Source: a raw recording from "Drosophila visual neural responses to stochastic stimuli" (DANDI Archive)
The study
The authors alter ion channel expression in single cell types of the fly motion-detection circuit and ask how input timing sets the speed tuning of motion detection. T4 (light edges) and T5 (dark edges) are direction-selective cells; Mi1 is one of the excitatory inputs to T4.

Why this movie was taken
It is one of many recordings collected to compare T4/T5 responses between manipulated and control flies. Going by its label (T4T5_GC6f_Mi1), this female is a genetic control: Mi1 driver, no manipulation. Two-photon imaging (930 nm) of the optic lobe in a living fly; T4 and T5 express GCaMP6f (brighter when calcium rises). Left: fluorescence, fixed contrast. Right: dF/F against each pixel's 25th percentile in this clip, -33.1% (black) to +496.3% (white). Clip 0 to 59.69 s, 195 frames, each averaging 4 raw frames at a stated 13 Hz (about 0.31 s per frame; the series header says 3 Hz, taken as an error), so faster changes are blurred. It covers only raw frames 1-780 of 11199. Visual stimuli were used, but their identity and times here are not stored. Stripes or uniform flicker are probably stray stimulus light. Frames appear already motion-corrected, so black margins and jumps can occur; 2 raw frames were moved back. Smoothed 1 px, enlarged 2x; scale unknown; possibly rotated or mirrored. No structures are labelled. The clip was not chosen for its content.

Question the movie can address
Does fluorescence change during the clip and, if so, where, when and for how long?

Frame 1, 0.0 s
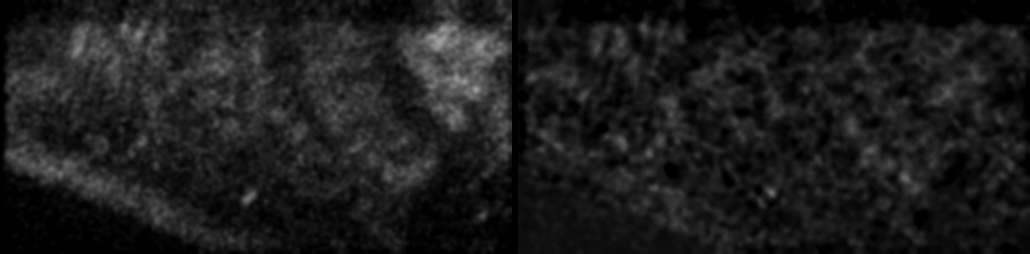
T4 and T5 neurons, the fly's first strongly direction-selective cells, are at or near resting calcium as the clip opens. Their dF/F is low and finely speckled everywhere, with no layer or patch standing out, and the tiny brighter spots are as likely photon noise as activity.

From other work, T4 dendrites in the medulla compare inputs from neighbouring points in the visual field, including fast excitation from Mi1, and respond to moving light edges; T5 dendrites do the same for dark edges in the lobula. Both send axons to the lobula plate, where four layers each carry one motion direction. Depolarisation opens calcium channels, and GCaMP6f reports the calcium entry with a lag. Because motion detection depends on differences in input timing, altering ion channels in an input such as Mi1 could shift speed tuning. This control fly supplies the unmanipulated comparison.

The raw fluorescence outlines a broad, dim expanse, probably lobula plate terminals, a brighter wedge beside it, and a narrow oblique band along the opposite margin that could be a dendritic layer or cell bodies. These identities are guesses. Brightness here mixes indicator amount with resting calcium, so the brighter wedge need not be more active; its dF/F is no higher than its neighbours'.

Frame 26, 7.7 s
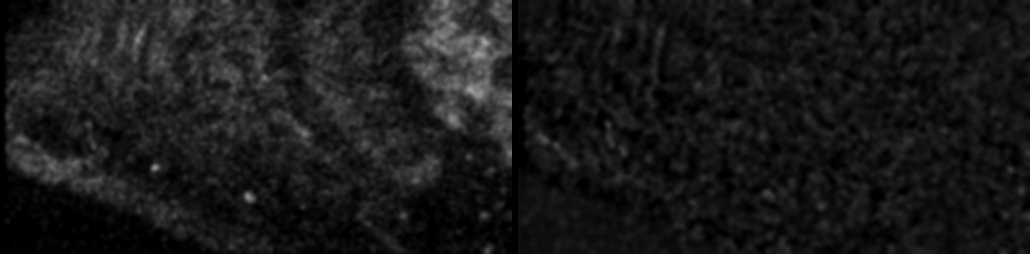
T4 and T5 stay near resting calcium for these first 7.7 s: no layer or column shows a sustained dF/F rise, and the faint signal at the start settles into a lower, even speckle within a few seconds. That early excess is spread across the tissue in a displaced frame, so a settling focus or alignment explains it better than a calcium decay.

Fine parallel processes, perhaps T4/T5 axons, flicker in dF/F as thin streaks with dark edges beside them. Slight tissue movement would do this, whereas calcium entry should brighten whole processes. A thin neurite also becomes visible beyond the broad neuropil, with little matching dF/F, again suggesting a small focal shift. The compact spot near the oblique band persists, so it is a real structure, not photon noise.

This quiet would fit direction-selective cells receiving no effective moving edge, but the stimulus is unknown, and brief or weak responses could be lost in averaging.

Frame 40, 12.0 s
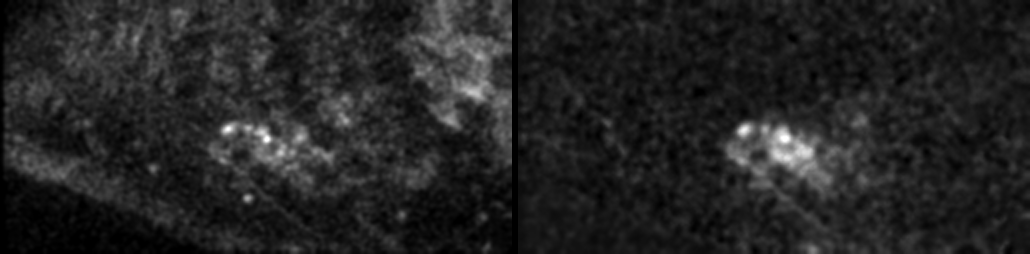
T4/T5 processes have left rest: strong, local calcium signals appear within about 1.5 s and shift from one group of processes to the next. Until 9.8 s dF/F stays flat. At 10.5 s the thin neurite beyond the broad neuropil brightens in dF/F, and by 11.4 s a compact, curved patch lights up at the neuropil's edge. By 12.0 s that patch has largely faded, and a larger, beaded cluster beside it is bright, with a second thin process now brighter and apparently leading to it. The rest of the tissue stays near baseline, and nearby landmarks hold still, so tissue movement explains this poorly.

T4/T5 processes are arranged as a map of visual space, so an edge crossing the visual field probably recruited neighbouring columns in turn. The beads could be axon terminals, though dendrites are possible. The faint, even background light, also present outside the tissue, has been climbing since about 9.5 s. If it is stray light from the screen, the screen is getting brighter, so a light edge is probably driving T4. Three other control flies of this study also become active at about 12 s, which makes spontaneous activity unlikely. One pass cannot show direction selectivity.

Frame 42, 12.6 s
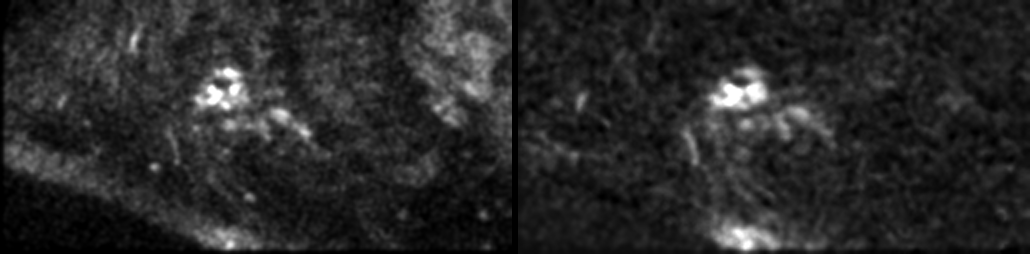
T4/T5 activity keeps passing to neighbouring processes, and a second part of the circuit now joins in. Two beads already active at 12.0 s peak at 12.3 s and are dim by 12.6 s, while faint foci just deeper in the neuropil grow into a compact, brighter cluster, leaving a weaker arc behind. This relay extends the earlier sequence and fits an edge sweeping across the retinotopic map. The even background light keeps climbing over the same interval, as a light edge filling the screen should make it do.

Meanwhile, one stretch of the oblique band starts to rise at 12.3 s and is bright by 12.6 s. Faint fibres appear between it and the cluster, with a short thin process brightening alongside. The band may be a dendritic layer whose axons feed these terminals; its local, continuous glow makes a dendritic layer somewhat likelier than cell bodies, but no connection can be traced.

Compact landmarks stay in place, so sideways movement is excluded as the main cause; a slight focal shift could sharpen the bead's rapid fading.

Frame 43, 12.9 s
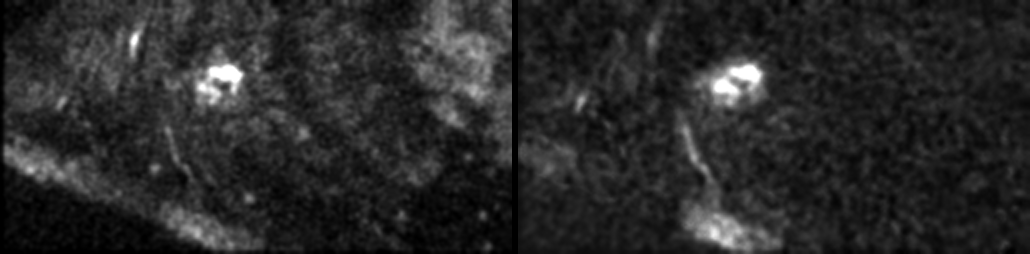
T4/T5 activity continues its march through neighbouring processes. The arc left behind at 12.6 s has almost returned to baseline, and within the compact cluster the calcium signal shifts to the side away from that arc. A previously weak strip there becomes one of the brightest spots, while a bright lobe nearer the arc dims. This keeps the earlier direction of travel, as expected if an edge is still crossing the retinotopic map. The arc's loss within one averaged frame is fast, so a small focal change may contribute.

The active stretch of the oblique band also advances along the band. The thin process beside it now lights up over a longer length and nearly reaches this stretch, strengthening the idea that the band holds T4/T5 dendrites or cell bodies supplying fibres. Its far end does not run into the cluster, however, so whether the two belong to the same cells remains a guess. Another fine process farther along the neuropil brightens modestly, perhaps an axon of newly recruited cells.

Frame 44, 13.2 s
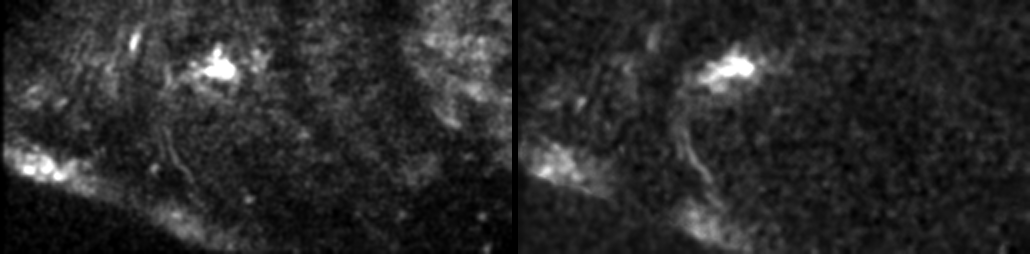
T4/T5 calcium activity now appears in a separate stretch of the oblique band, while the stretch active at 12.9 s starts to dim. The first stretch had been advancing along the band toward this new site, which lies ahead of it across a quieter gap. One edge moving steadily across a mapped dendritic layer would produce this order, if the gap holds cells that are out of focus or do not respond. In raw fluorescence the new site resolves into packed, rounded spots, which could be dendritic clusters or cell bodies. In other work T4 and T5 cell bodies lie in the cortex of the lobula plate, and T4 dendrites lie in the innermost medulla layer (PMC6797552). A mapped sweep next to incoming fibres suits dendrites better.

The cluster's two bright lobes give way to one oblique bar, as the lobe nearer the old arc fades and the space between them fills, so the march continues inward at a slower step. The thin process stays active, a parallel one appears beside it, and a faint arc now curves from them toward the cluster. This strengthens the case that they are axons supplying these terminals, though a small focal shift could also reveal them.

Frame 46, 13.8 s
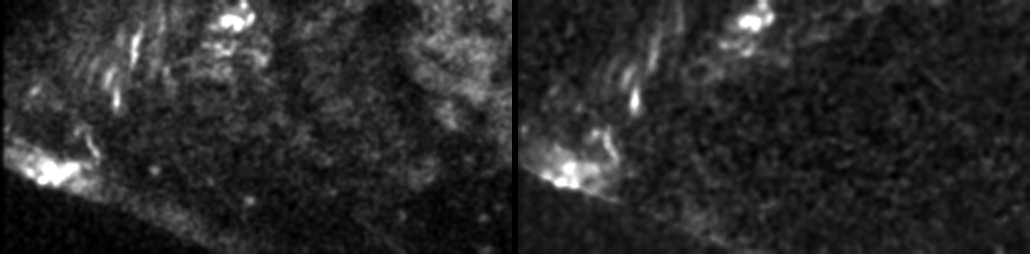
T4/T5 activity moves on to new processes at several sites. The cluster's bar breaks into fine, fading branches by 13.5 s, while separate beads deeper in the same direction appear and become very bright by 13.8 s, so the inward march goes on. The beads lie at the edge of the view, so their full extent is unknown.

In the oblique band, the first active stretch and its thin process fade together. The second stretch intensifies, and a hooked process beside it brightens with it. This repeated pairing strengthens the idea that band and processes belong to the same cells, perhaps dendrites with axons.

Several fine parallel processes near the second stretch also brighten along their lengths. Without the dark edges seen at 7.7 s, and with landmarks steady, calcium entry explains this better than sideways movement. Terminals, band and processes can all be recruited by one edge, because each T4 cell has a dendrite, a fibre and a terminal at different places, each ordered by visual position.

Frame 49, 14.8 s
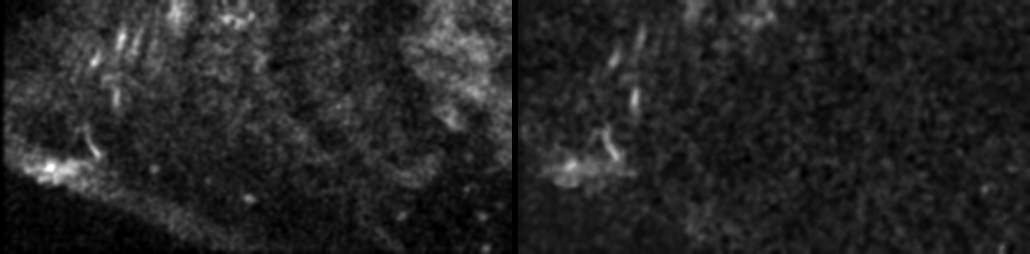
T4/T5 activity is now winding down at most sites, though neighbouring processes are still briefly recruited. The deep beads stay bright at 14.2 s and drop sharply by 14.5 s; by 14.8 s they hold a little under half of their peak dF/F. Such a decline fits calcium entry ending and calcium being cleared, with GCaMP6f's own decay included; no further cluster takes over within view.

Among the parallel processes, activity spreads both ways: one farther along the neuropil brightens at 14.2 s, then two on the opposite side peak around 14.5 s as earlier ones dim. One edge can still explain this, because in the chiasm the fibres of neighbouring T4 or T5 cells may run several bundles apart (PMC6797552), so their order there need not follow the visual map.

The second band stretch fades from 13.8 s, whereas the hooked process peaks at 14.2 s and outlasts it. Its lower end now nearly meets the band, supporting a link, but the different timing means they need not be the same cells; longer calcium entry or slower clearance there is possible. The thin rim at the tissue margin disappears abruptly by 14.8 s, probably a small shift.

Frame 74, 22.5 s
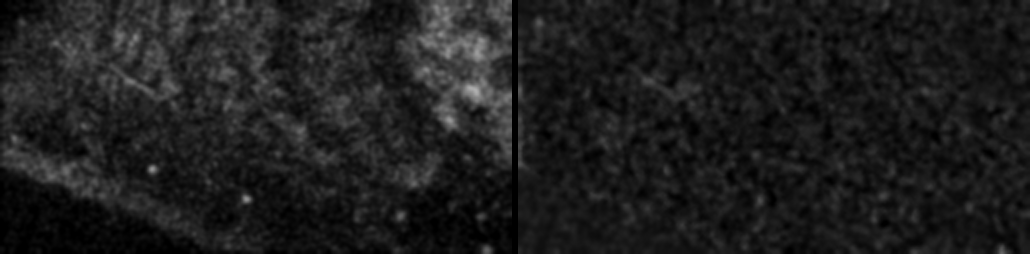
T4/T5 cells return to resting calcium, ending a bout that began near 10.5 s, but compartments recover at different speeds. The parallel processes are nearly at baseline by 16.0 s, while a patch at the view's edge rises again briefly at 16.0 s and is nearly gone by 17.2 s. The second band stretch fades over similar seconds. The hooked process takes about 2 s to halve, is still raised at 17.2 s and only a trace by 18.5 s. That tail exceeds GCaMP6f's usual sub-second decay, so calcium probably lingers or keeps entering there.

A weak, diffuse glow along the band between its two active stretches lasts until about 18.5 s. Part of it is even background light, which stays high inside and outside the tissue from about 13 to 21 s, so the glow says little about somata or dendrites.

T4/T5 cells rest while that background is steady, as expected if the screen is lit but nothing moves on it. At 22.2 s the background starts to dim, and a thin oblique process crosses the parallel ones with a weak dF/F rise that continues at 22.5 s. The frame has also shifted slightly, so a focus change may contribute, but early recruitment is somewhat likelier.

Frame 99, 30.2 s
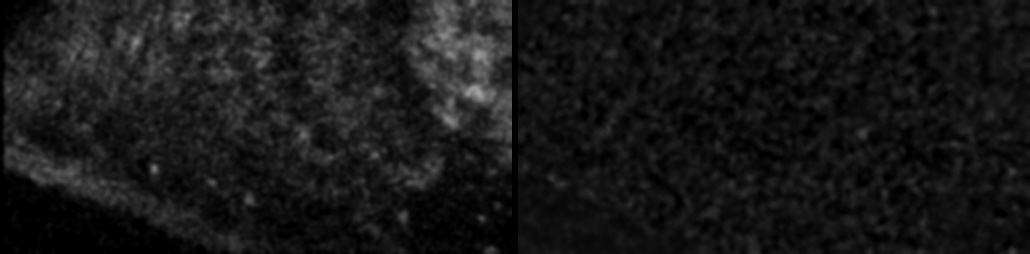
T4/T5 neurons fire a second, shorter bout and then return to rest. A bead at the neuropil margin lights up at 23.1 s, and by 23.7 s a thin process beyond the neuropil, beads along the edge and a fibre continuing the line are bright. Activity then runs inward through the terminal clusters until about 25.5 s. The terminals occupy the same strip as in the first bout and fire in the same order.

Their inputs differ. Long oblique fibres and a patch at the far side of the tissue peak at about 24.3 to 24.9 s, although that patch was silent in the first bout. The hooked process and both band stretches of the first bout stay near baseline; only the quiet gap between them brightens. The even background light falls through the bout, so a dark edge is probably crossing. T5 cells, which prefer dark edges and receive input in the lobula, would then be active (PMC6797552, PMC7069908), and the far patch may be lobula. That assignment is a guess, and the lit gap in the band does not fit it simply.

A single compact spot at the neuropil margin, perhaps one terminal, stays bright from 26.5 to 27.7 s and is gone by 28.9 s, so it may have acted alone.

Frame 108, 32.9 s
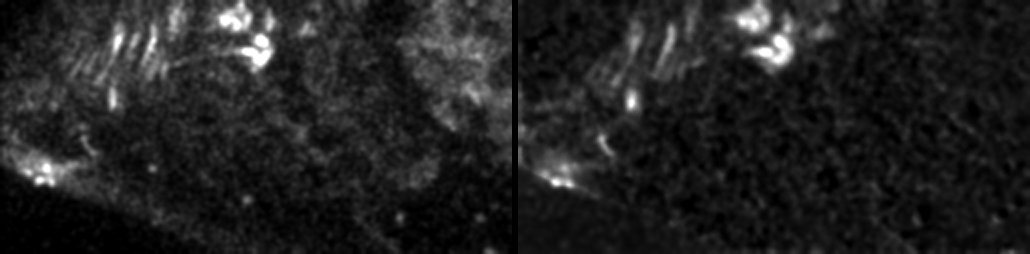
T4/T5 neurons begin a third bout, recruiting their compartments in a different order. They stay at rest through 31.4 s; by 32.0 s a few of the parallel processes brighten, and by 32.6 s their neighbours on both sides and a bead near their ends have joined. By 32.9 s dF/F peaks in processes nearer a terminal-like cluster, which goes from barely raised to intensely bright within about 0.3 s. Steady landmarks and this local rise indicate calcium entry.

A fine process tapers from the cluster back toward the parallel ones, strengthening the idea that they are axons supplying such terminals, though it cannot be traced fully. The second band stretch, with its packed spots, and the hooked process light up together again, so their link looks more reliable.

Processes recruited late in the first bout now lead, with no earlier activity in the outlying neurite. The even background light starts to climb again at 32.3 s, so this is probably another light edge driving T4, now entering from the other side of the visual field. The return of the band, hooked process and parallel processes, which were not the sources active in the second bout, supports that.

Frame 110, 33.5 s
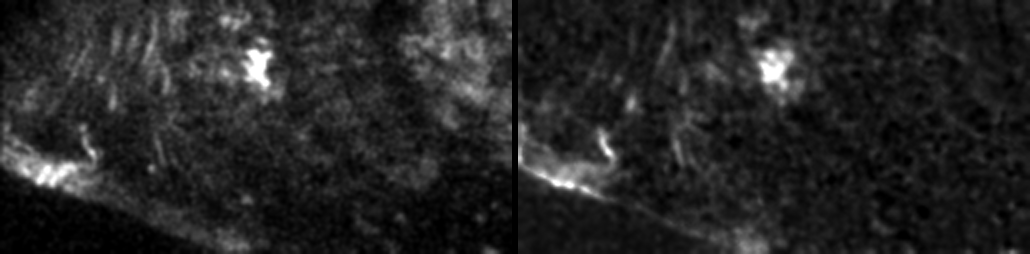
T4/T5 activity sweeps on through neighbouring compartments, in the reverse order of the first bout. Terminal-like beads at the edge of the view fade by 33.2 s, as the adjoining cluster fills in and peaks. By 33.5 s that cluster is smaller and its activity has moved farther from the view's edge, with a faint patch just beyond. These terminals lie in a strip beside the one used in the first bout. In other work each lobula plate layer holds terminals of one direction-selective subtype (PMC7069908), so a second subtype is probably answering an edge that travels the opposite way.

The oblique band agrees: its second stretch and the hooked process intensify at 33.2 s, then the first stretch begins to glow at 33.5 s. The paired thin processes near the first stretch emerge over the same interval and end in a fine fork, while the parallel ones dim.

The second stretch now resolves into short oblique stripes, weakening my case for rounded cell bodies and reviving dendrites or fibres. The sharp rim at the tissue margin may partly reflect a small shift.

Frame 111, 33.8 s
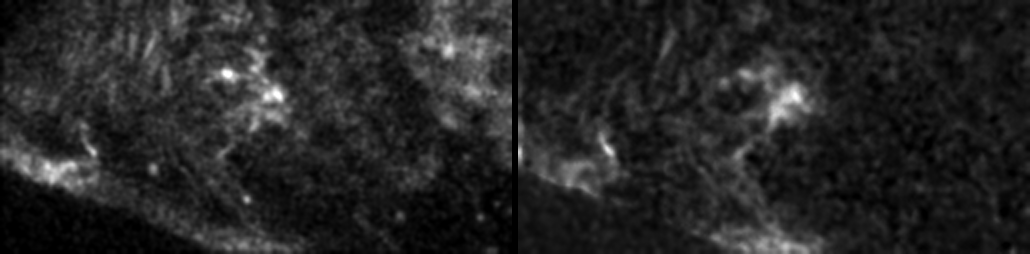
T4/T5 activity moves on to the next processes and, for the first time, forms a nearly continuous path between the neuropil cluster and the oblique band. The compact terminal-like core loses its intense calcium signal within one averaged frame, as a neighbouring lobed patch farther from the view's edge takes over and weaker beads persist on its other side. From this patch a process tapers toward the band, and fine fibres carry a faint dF/F rise most of the way to the first stretch. This strengthens the idea that band, fibres and terminals belong to the same cells, though gaps remain and a small focal shift could have revealed the fibres; the margin's sharp rim vanishes at the same moment.

The first stretch brightens and its activity extends away from the second stretch, which dims with the hooked process. In the first bout activity moved along this stretch toward the second one, so the band now runs backward both between stretches and within one. Terminals and band reverse together, as expected if both are mapped onto visual space and the edge is moving the other way.

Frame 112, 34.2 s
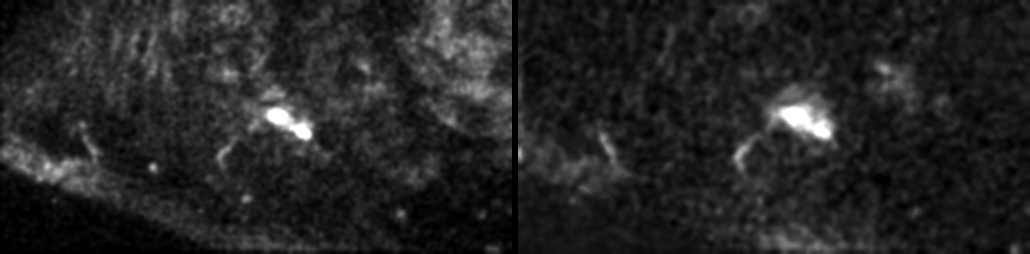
T4/T5 activity concentrates in the next terminal-like pair of swellings, which goes from weak to very strong calcium within one averaged frame. These swellings lie beside the 33.8 s patch, nearer the neuropil margin and farther along the march, while that patch fades to a dim halo and the beads behind it return nearly to baseline. Their dF/F reaches the top of the display range, so the true peak may be larger. So sharp and local a rise fits strong calcium entry at a few terminals, perhaps as an edge reaches the next columns.

A weaker patch also lights up at 34.2 s, across a darker gap that runs along the neuropil. It lies in a separate strip beside the march rather than ahead of it. It is probably another lobula plate layer, whose cells are driven less well by the same edge.

The bent process leading toward the swellings brightens and is traceable almost to them, strengthening its case as their axon. Yet the fibres beyond it fade as the band's first stretch dims, so the path I described at 33.8 s may have combined different cells. One compact landmark also dims, so a small focal shift may contribute to the fibre loss.

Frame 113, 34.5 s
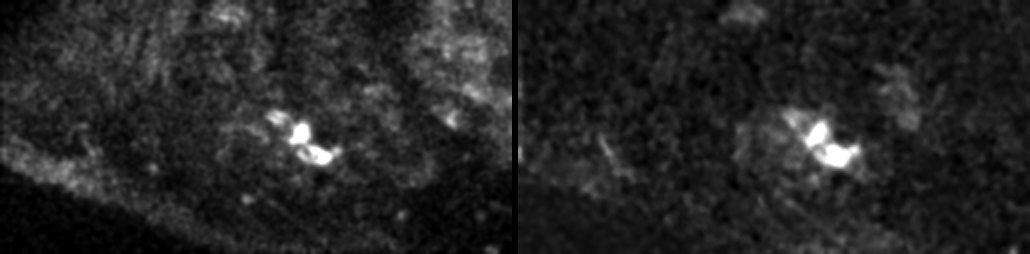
T4/T5 activity steps on to the next terminal-like swellings, now heading for the neuropil margin where the first bout began. The swelling nearest the view's edge, brightest at 34.2 s, drops to a modest dF/F within one averaged frame, while its partner stays intense and a new lobed swelling with a short side branch lights up just ahead. Compact landmarks nearby hold position, so this is a handover between compartments, as expected if an edge is reaching neighbouring columns, rather than sideways movement.

The bent process vanishes as the swelling it approaches fades, which supports their belonging to one cell. Its loss is fast for GCaMP6f decay, however, and another compact landmark dims further, so a small focal change probably contributes.

The weaker patch across the darker gap moves the same way in step with the main swellings, so one edge seems to drive two strips, probably two layers, with different strength. A patch at the view's edge, behind the march, also brightens again about 1.6 s after its first peak. A similar second rise followed the first bout, so it is probably a delayed response there rather than a second edge. The band's first stretch and the hooked process continue to fade.

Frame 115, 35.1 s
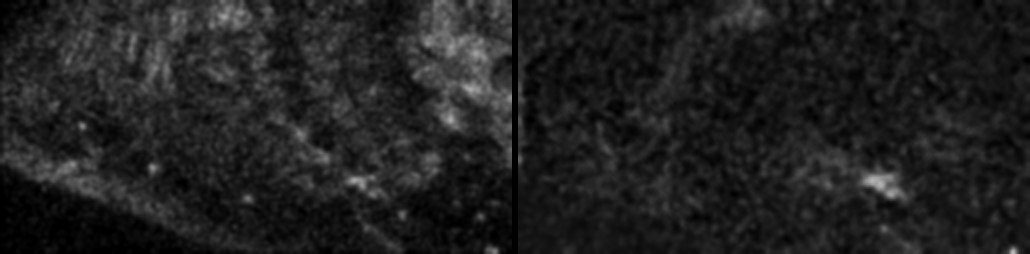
T4/T5 activity reaches the neuropil margin as the third bout wanes. The swellings that were intense at 34.5 s fall to a modest dF/F at 34.8 s and nearly to baseline by 35.1 s. Meanwhile a new terminal-like swelling nearer the margin peaks at 34.8 s, then gives way to a weaker, two-lobed patch slightly farther on. Steady compact landmarks favour another handover between columns over sideways movement.

The thin neurite beyond the neuropil, probably the one that led the first bout, starts to rise at 34.5 s, peaks at 34.8 s and is already fading. The margin was recruited early in that bout and is recruited last here, so the terminal sequence really does run backward, along a neighbouring strip. An edge travelling the opposite way fits well, since separate direction-selective subtypes end in separate layers.

The weaker patch across the darker gap shifts toward the margin as well and fades by 35.1 s, keeping step with the main march. The hooked process is only a trace.

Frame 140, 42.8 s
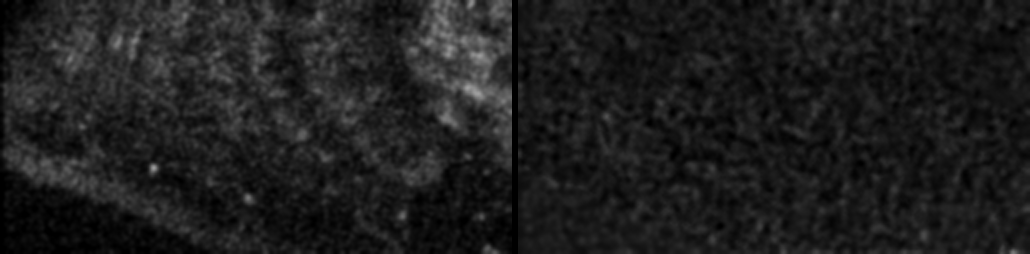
T4 and T5 neurons return to resting calcium, and the third bout ends cleanly. The two-lobed terminal-like patch at the neuropil margin, still active at 35.1 s, is at baseline by 36.3 s along with the outlying neurite, and no neighbouring column takes over. Recovery within about 1.2 s fits calcium entry stopping and prompt clearance. The hooked process also recovers faster than after the first bout, so its earlier tail more likely reflected prolonged drive than a fixed clearance limit.

The oblique band then responds alone. Its middle stretch, the gap left quiet in the first bout and lit in the second, rises from 36.6 s, peaks near 37 s at about 80% dF/F and decays over roughly 2 to 3 s. The even background light is still climbing then, and two other control flies show a small rise at the same time, so late visual drive explains it better than a small shift. The thin line along the tissue margin is more likely movement.

From about 38 to 43 s the background stays high and steady and the cells are quiet. This suggests that steady light alone does not drive them strongly, and that they need a moving edge.

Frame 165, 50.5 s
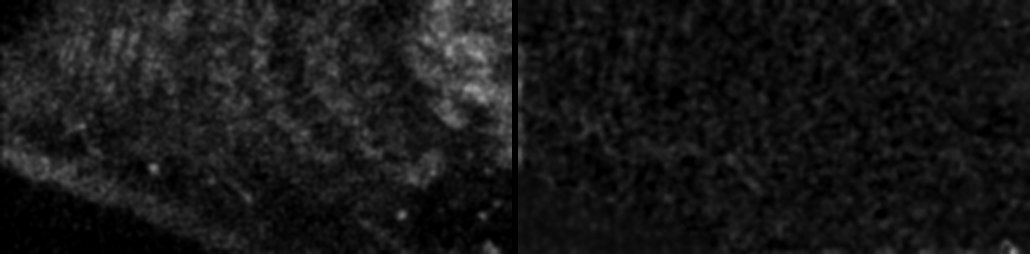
T4/T5 neurons fire a fourth, brief bout and return to rest, crossing the neuropil in the same order as the third. Beads near the view's edge light up at 44.9 s, and by 45.2 s two intense terminal-like swellings are active deep in the neuropil. Activity then passes to a swelling nearer the margin and ends in a lobed patch there at 46.8 s, with a diffuse rise in the strip across the darker gap. The swellings lie in the strip used by the third bout, not the first.

The inputs match the second bout instead. The patch at the far side of the tissue rises at 45.5 s and peaks at about 180% dF/F at 45.8 s, with long oblique fibres active from 45.5 to 47.1 s. The hooked process and both band stretches stay near baseline. The background light falls from about 44.6 to 48 s, so this is probably a second dark edge, moving the opposite way and driving T5.

Bouts one and two ran inward, three and four outward, in two neighbouring strips. This is what direction-selective subtypes ending in separate layers should do. Activity is nearly gone by 47.4 s. The fine process visible at 50.5 s has little dF/F, probably a focal change.

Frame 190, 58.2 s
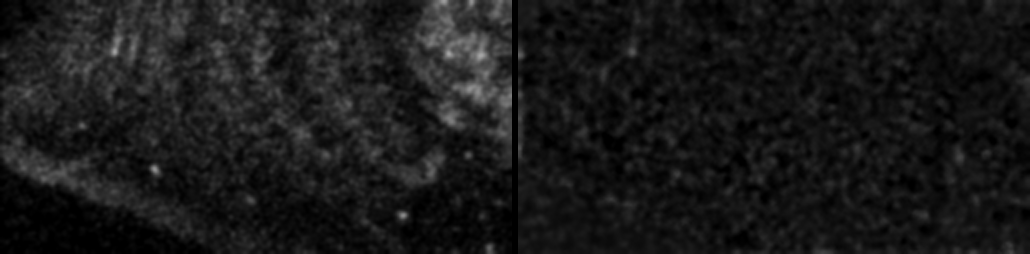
T4 and T5 neurons stay at resting calcium after the fourth bout, with no layer, terminal cluster or stretch of the oblique band showing a sustained dF/F rise from 50.5 to 56.9 s. Scattered specks do not persist or pass to neighbours as the bouts did. The fine process seen at 50.5 s is reduced to a compact spot by 51.7 s without a dF/F change, supporting a small focal shift.

At 58.2 s one or two of the parallel processes, probably axons, brighten, with a weak, matching dF/F streak. The third bout also began in these processes, so this could be early recruitment of another, but a single view cannot exclude a focal change.

This quiet rivals the opening one, and the bouts began about 13, 9 and 13 s apart, so activity does not recur at one fixed interval. The even background light is low and steady through most of it, as it was before the first and third bouts, and creeps up only from about 57 s. A dark, still screen probably explains the rest.

